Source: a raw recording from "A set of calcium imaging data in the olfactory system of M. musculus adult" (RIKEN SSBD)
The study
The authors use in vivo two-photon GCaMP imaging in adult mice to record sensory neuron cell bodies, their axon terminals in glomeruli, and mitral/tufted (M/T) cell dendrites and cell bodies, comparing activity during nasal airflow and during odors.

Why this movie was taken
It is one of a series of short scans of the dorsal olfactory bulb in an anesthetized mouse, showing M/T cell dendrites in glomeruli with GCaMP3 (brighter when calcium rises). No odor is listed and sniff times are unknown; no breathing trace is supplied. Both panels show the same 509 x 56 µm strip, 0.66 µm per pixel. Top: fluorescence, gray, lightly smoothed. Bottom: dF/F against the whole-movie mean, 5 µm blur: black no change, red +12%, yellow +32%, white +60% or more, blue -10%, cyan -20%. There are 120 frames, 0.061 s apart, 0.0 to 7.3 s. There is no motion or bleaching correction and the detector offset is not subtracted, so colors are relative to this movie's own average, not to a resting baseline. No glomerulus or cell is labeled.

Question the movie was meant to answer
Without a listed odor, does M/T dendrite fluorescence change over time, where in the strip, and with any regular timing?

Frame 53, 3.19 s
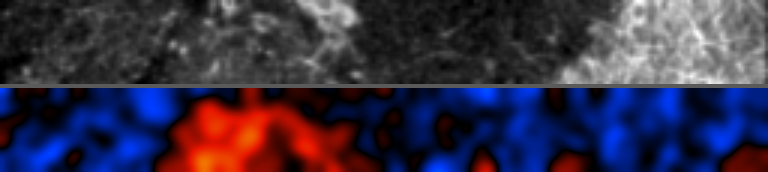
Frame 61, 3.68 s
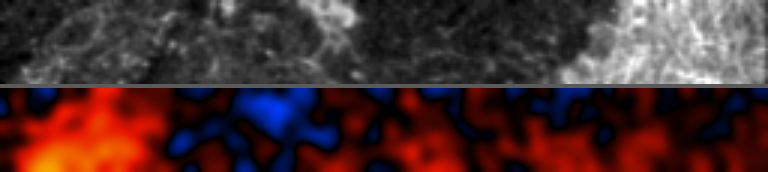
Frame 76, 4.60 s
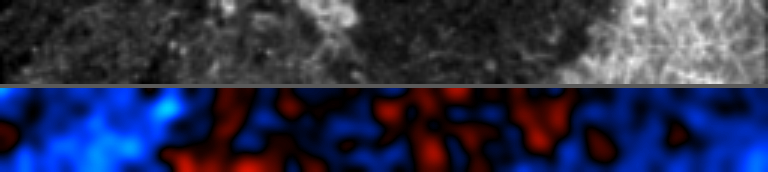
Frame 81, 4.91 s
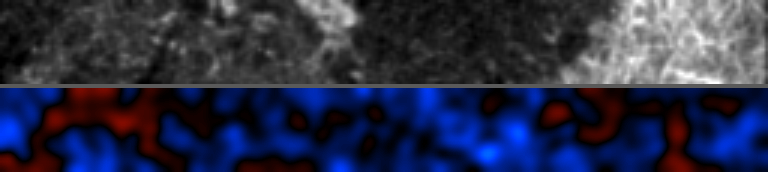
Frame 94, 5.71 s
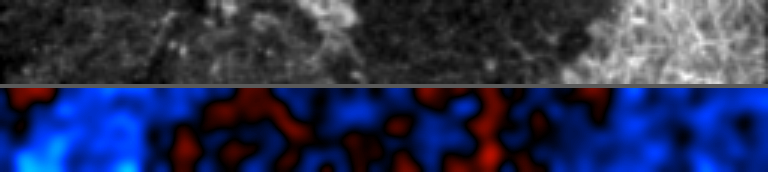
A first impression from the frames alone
Intermittent, zone-wide calcium-like episodes with nearly the same footprint, in dendrites that ignore the 2.7 Hz beat. Seen: the zone sits near average for seconds, then brightens as a unit to about +9-10% at 3.13-3.19 s and +9% at 6.44 s. A weaker rise reaches +6% at 1.78 s. The two large episodes fill almost the same territory, from the gap to the foot of the branched structure. Each rises in roughly 0.1-0.25 s and halves in about 0.2 s, while the far zone and large tuft are at or below average. Established: external tufted and mitral cells can produce glomerulus-wide, near all-or-none bursts or long-lasting depolarizations through recurrent excitation and electrical coupling. Inference: this may be a spontaneous glomerular network burst rather than an airflow response. The similar peak size and footprint favor a unit event, but there are only two clear examples. A local depth shift is not excluded.

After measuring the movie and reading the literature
One glomerulus-sized patch flares twice, off the beat
In one anesthetized mouse's smell center, one patch about the size of a single glomerulus brightened briefly twice in seven seconds while other patches pulsed at a steady, probably breathing-paced, rhythm; the flares look like calcium signals, but two events cannot show whether they were spontaneous bursts or occasional responses to a breath.

What this movie cannot test comes first: there is no breathing trace, structural label, focus control or naris block, so the cause is untested, and the case rests on 2 large events in 1 zone of 1 movie.

In the mouse olfactory bulb, mitral and tufted cell dendrites meet in glomeruli, each serving one odorant receptor. Here several zones pulse near 2.7 Hz, plausibly breathing. One zone, between an oblique dark gap and a branched structure, does not: its amplitude at that frequency is 0.22%, at the measurement floor, against 3.1% in the tuft and 4.6% in the left zone, and this holds in six different boxes.

Instead it flares: +10.8% at 3.13 s and +9.6% at 6.44 s, each 0.27-0.35 s wide, noise near 0.9%. An outline drawn on either flare alone recovers the other (8.8 and 9.8%). Lateral shift never exceeds 0.16 pixel, and fine texture brightens with diffuse light as in the beating zones, unlike simulated blur. Most surrounding regions stay within their usual range, though a cell at the top edge also rose in the first flare, and 64% of left-zone pixels rose in the second. A calcium signal in a patch 85-90 um wide, about one glomerulus, is therefore likely but not proven.

The stronger parts of the first reading fail. Overlap of the two footprints is 0.52. Interior patterns are reproducible within a flare (0.74, 0.58) but correlate only 0.26 between them. Rises from the preceding level are 13.7 and 8.3%, with bumps of 3.9-7.5% beneath. The second flare ranks only fifth among local jumps in the strip. Nothing shows an all-or-none unit.

Independence from breathing is not established. Both peaks fall at similar beat phases, 0.35 and 0.39, after the first and third highest of nineteen tuft peaks, and slow drift is shared with the tuft (0.53). These are post hoc coincidences; beat swing does not predict zone jumps (rho 0.15).

Repetition was not testable: 0 of 3 other movies allow it.

The source, probably Iwata and colleagues 2017, could not be opened. The nearest paper opened saw glomerular neuropil transients under anesthesia only with deep breaths; spontaneous bursts are known in slices and ongoing fluctuations in awake mice. The verdict is a probably real glomerulus-sized calcium event of a familiar kind, trigger undetermined.

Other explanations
1. Intermittent breath-gated response (about 40-45%). For: both peaks at nearly the same phase of the tuft beat (0.35, 0.39; chance about 0.08), each about one cycle long, following the 1st and 3rd highest of 19 detrended tuft peaks (post hoc p about 0.018). Against: cycle swing ranks only 4th and 15th; across cycles swing does not predict zone jump (rho 0.15, p 0.54), nor clearly does peak level (rho 0.32, p 0.18); high tuft peaks at 0.74, 3.74 and 5.95 s had little zone jump; bumps at 0.67 and 1.78 s are at phase 0.78, 0.77.
2. Local depth shift (under 10%). For: no z control. Against: no lateral shift, no blur, cluster and right flank flat; a repeated z-step should repeat one map. A rise of an in-focus structure from out-of-focus depth is not excluded by the blur test.
3. Whole-field light change, bleaching, repeated frames: excluded as the cause by locality and no repeated frames.
4. Processing: all 120 frames were used, so excerpting did not create it. The gray panel is only lightly smoothed and shows it too, so the 5 um blur and color scale did not create it; they do round the borders. dF/F against the movie mean can make quiet periods look negative and, with detector offset left in, distorts percentages. A 0.061 s frame cannot resolve the onset.
5. Several dendrites or two glomeruli: partly supported by the low interior correlation. Bottom-first half-rise (2.98 v 3.04 s; 6.34 v 6.38 s) is below one frame, so no propagation claim.
6. Deep breath (PMC3578271): not excluded; tuft intervals stay 0.31-0.43 s and no zone-sized neighbor shares the flare beyond its null range.

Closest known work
NEAREST: PMC3578271 (opened): two-photon dye imaging in anesthetized mouse; no spontaneous transients in glomerular neuropil except ones tied to infrequent deep breaths. Same: glomerular scale, anesthesia, no odor. Differs: mixed-cell dye; here M/T GCaMP3. Left as new: 2 brief local flares in 1 zone next to beating zones, with the breath link untested.
PMC13116878 (opened): awake mice, Twitch-2B; ongoing glomerular calcium fluctuations, glomeruli as functional units, driven partly by airflow, suppressed by anesthesia. Differs: mixed labeling, awake, basal-level maps, not isolated 0.3 s events.
PMC5776129 (opened): slices; spontaneous long-lasting depolarizations at least partly generate mitral bursts at 0.3 Hz, ET cells burst at 2.6 Hz. The 3.3 s spacing here is one interval. Differs: in vitro, single cells; the rise and decay times seen, 0.75-1.2 s, are slower than here.
PMC8553344 (opened): slices; synchronous spontaneous LLDs used to recognize cells of one glomerulus; cites all-or-none activation near threshold. Differs: electrophysiology.
PMC3166066 (opened): rat in vivo; bulb single-unit spontaneous firing largely survives nerve block, 67% of monitored units respiration-synchronized. Differs: units.
PMC6597857 (opened): sparse clean-air responses (9.5% sTC, 0 of 89 MC). Differs: somata.
PMC3610170, PMC4219419 (opened): passages read, on odor-evoked M/T imaging, do not report this.
PMC2394498, PMC6772924: not in the open collection, not read.

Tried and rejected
Interior correlation of the color panel alone (r 0.03) was not used as proof that footprints differ; the split-half test was added. ICA gave a component on the zone (r 0.71) but mixed with the left zone inverted, so not independent evidence of a unit. Suppression of the left zone during flares rejected: changes -3.3 and +0.6% lie within its null range. Robust-z search was uninformative (2.2-3.5 main, 2.2-3.0 movie 15) and missed visible events. Bottom-to-top spread rejected as below frame resolution. Coherence with the tuft at 2.7 Hz (zone 0.27; left 0.97, branch 0.92, dark 0.73) is reported without a null and given little weight.

